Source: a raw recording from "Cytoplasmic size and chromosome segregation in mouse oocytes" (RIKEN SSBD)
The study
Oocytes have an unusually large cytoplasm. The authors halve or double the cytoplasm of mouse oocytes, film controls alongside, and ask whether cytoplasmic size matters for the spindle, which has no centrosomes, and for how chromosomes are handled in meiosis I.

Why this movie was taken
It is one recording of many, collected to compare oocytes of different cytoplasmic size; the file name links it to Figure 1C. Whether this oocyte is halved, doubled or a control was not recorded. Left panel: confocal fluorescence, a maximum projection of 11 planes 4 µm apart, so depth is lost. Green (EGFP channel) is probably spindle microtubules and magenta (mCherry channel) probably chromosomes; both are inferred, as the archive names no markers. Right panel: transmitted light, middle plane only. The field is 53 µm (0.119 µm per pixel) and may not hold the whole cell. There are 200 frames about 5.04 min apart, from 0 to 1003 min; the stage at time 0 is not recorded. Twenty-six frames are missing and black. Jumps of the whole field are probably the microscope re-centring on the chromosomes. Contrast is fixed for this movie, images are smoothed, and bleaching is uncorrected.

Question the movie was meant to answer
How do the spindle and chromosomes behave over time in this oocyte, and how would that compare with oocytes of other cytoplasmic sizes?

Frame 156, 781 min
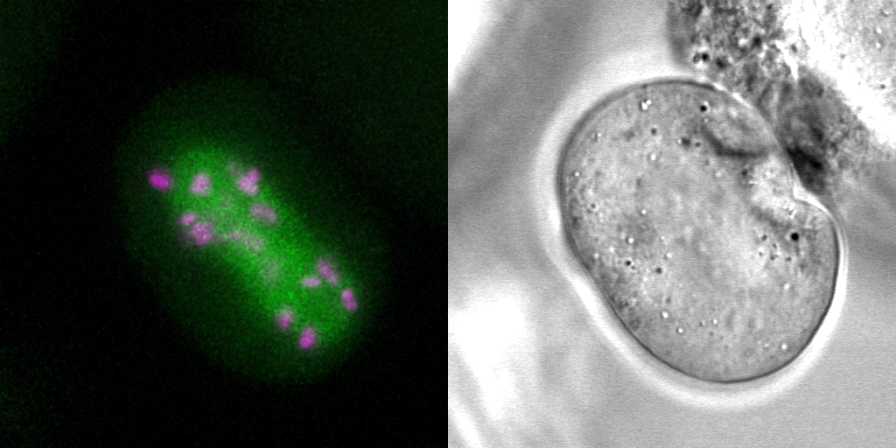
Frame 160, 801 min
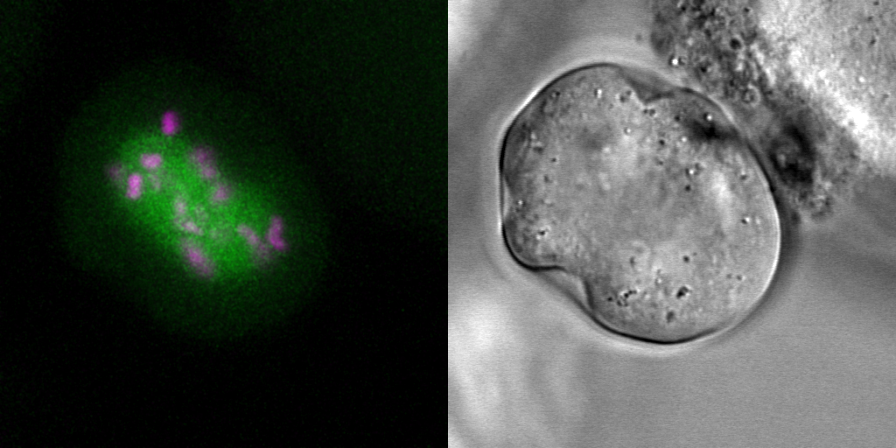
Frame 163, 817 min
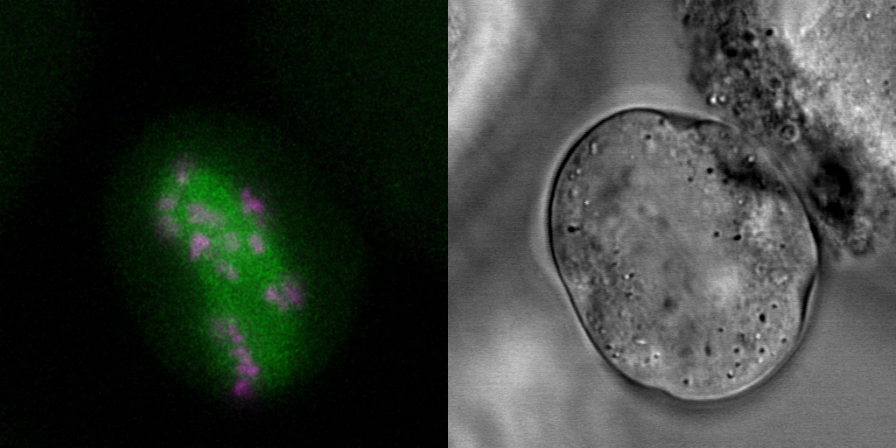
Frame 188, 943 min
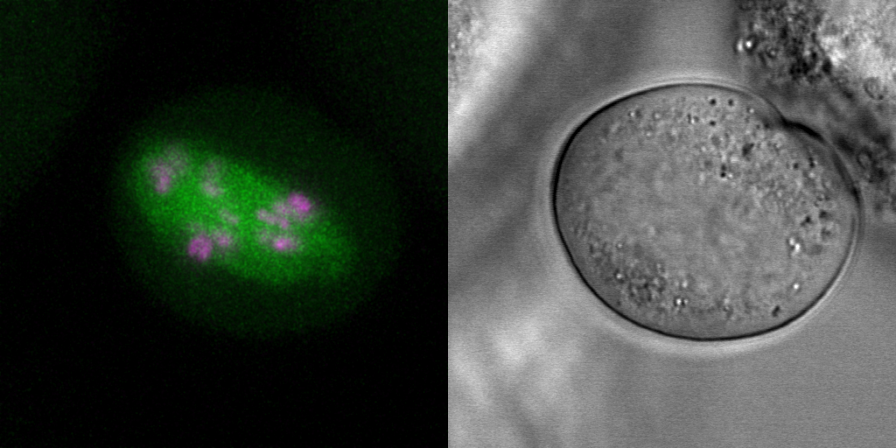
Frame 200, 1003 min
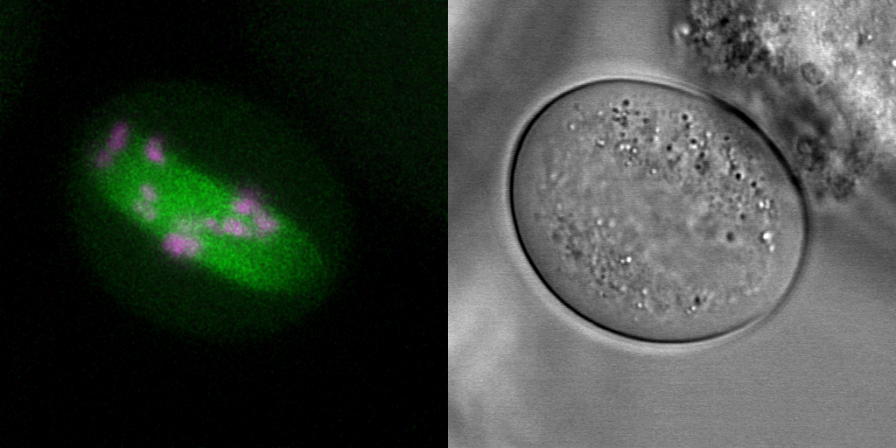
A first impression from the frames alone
The polar body may achieve partial congression at the end: a loose oblique band near mid-spindle with a few chromosomes left toward one pole. Seen: at 943, 973 and 1003 min the larger groups lie, by my rough estimate from the sheets, about 45-70% of the way along the spindle, arranged obliquely across it. A smaller set stays in the other half and at one tip. This differs from the scattering at 771-857 min and qualifies my earlier wording that no alignment occurs. Inference: the cell may be a slow prometaphase approaching metaphase with several uncongressed chromosomes, once the cortex quietens. Known: chromosomes near a pole often congress last. The stable grouping could also be a projection of two separate flank clusters.

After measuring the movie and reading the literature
Polar body chromosomes settle but barely align
In the small cell discarded by this dividing mouse egg, the chromosomes stop being tossed around and settle into a slanted band with stragglers at one end, which is much looser than a true alignment; of three such cells measured, only one, in another movie, gathered most chromosomes at mid-spindle, for about an hour.

The test that would settle this, chromosome positions in 3D, cannot be run: the movie holds maximum projections only. Superposition could itself make two flank clusters look like a band. What follows is narrower than the first reader's interpretation.

A mouse oocyte discards half its chromosomes into a small cell, the first polar body. Here the microscope moved from the oocyte to the polar body, which had built its own spindle. From about frame 188 the larger chromosome groups form a slanted belt, two flank clusters joined by a thin bridge; stragglers sit at the upper-left pole and the lower-right end is nearly bare. The 95th-percentile chromosome position moves from 0.96 to 0.77 of spindle length. The described picture is there.

Calling it congression is doubtful. The middle third gains only from 0.32 to 0.46 of the signal, against 0.89 in this oocyte's own metaphase I plate. Frames 137-153, amid scattering, show a similar excess, and 9 of 70 earlier windows match the end. The fall in spread came with spindle shortening at frames 171-173 and did not continue. The oblique-belt test is not significant in most frames.

Motion changes most clearly. Outline movement falls about fivefold and chromosome patterns become stable, from 0.32 to 0.88. The idea that a quieter cortex permits alignment did not survive testing. Within this movie the frame-by-frame link is weak (Spearman -0.26, and -0.19 after correction). In L6 the polar body is mostly smooth from about frame 145 but gathers its chromosomes only from about frame 174, and loosens again while smooth. In L23 a smooth polar body did not align and split unequally with laggards. A quiet cortex is therefore not sufficient; whether it is necessary is untested.

Across movies, clear partial congression occurs in 1 of 3 first polar bodies: in L6, 0.65-0.90 of signal lies in the middle third in 13 of 13 measured frames from 176 to 189. The fourth movie shows no polar body. So a polar body can gather its chromosomes, but the group is three cells and no rate can be given.

My best reading for this cell is a prolonged, poor prometaphase that settles into incomplete alignment (about 0.5); passive settling after spindle shortening is close behind (about 0.33). The source paper could not be opened and its abstract does not mention polar bodies. The nearest opened paper, PMC7125192, ties actomyosin to misalignment in whole oocytes. Slow congression with polar stragglers is ordinary; only the setting is new.

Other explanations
1) Passive settling: the spindle shortened and straightened and chromosomes stayed on its flanks. For: spread drops with spindle length at frames 171-173 (correlation 0.79) and not later; flank clusters are present by 182-186. Against: the bridge and the gradual emptying of the lower-right end over frames 184-194. About 0.33.
2) Projection of a tilted ring or two separate flank clusters: the maximum projection could produce the bridge and belt by superposition. Against: apparent spindle length stays 23-25 µm and the bridge recurs. About 0.12 as the whole explanation.
3) Misplaced spindle ends or spindle outside the stack: thresholds of 0.3, 0.4 and 0.5 give 0.50, 0.46 and 0.42 in the middle third for frames 194-200, so size, not direction, depends on the threshold. About 0.04.
4) Noise or repeated frames: black frames excluded, layout coherent across separate frames. Below 0.02.

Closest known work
Nearest opened: PMC7125192 (matched passages): extra-soft mouse oocytes misalign MI chromosomes, attributed mainly to cytoplasmic myosin-II. Same: altered actomyosin mechanics with poor alignment. Differs: oocytes in MI, not polar bodies. What is left as new: a live record of partial, reversible gathering of chromosomes in a first polar body, clear in 1 of 3 cells.
PMC3179692 (opened for 'first polar body', no match): abstract treats spindle-cortex forces in second polar body extrusion, not alignment inside a polar body.
PMC7253481 (opened, matched passages): kinetochores and Prc1 in spindle bipolarisation, same laboratory; oocytes only.
PMC4963123 (not opened; abstract): RGS2 and tubulin in spindle and polar body; no congression in the abstract.
PMC13258745 (not opened; abstract): actomyosin contraction helps peripheral and polar chromosomes reach the mitotic spindle in human cells.
Ten searches found no live record of congression in a mouse first polar body; openly licensed titles and abstracts only.

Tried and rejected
Rise in the middle third as proof of congression: rejected, frames 137-153 reach about the same excess. Loss of axial spread as proof: rejected, it comes with spindle shortening. Oblique slab test: suggestive only. Quiet cortex as the cause: tested in all 3 polar bodies and not supported. Spot counts: overlap makes them fall from about 21 to 15, so unused. Positive controls (MI plate, L6 MII plate) passed. 3D projection: impossible here.

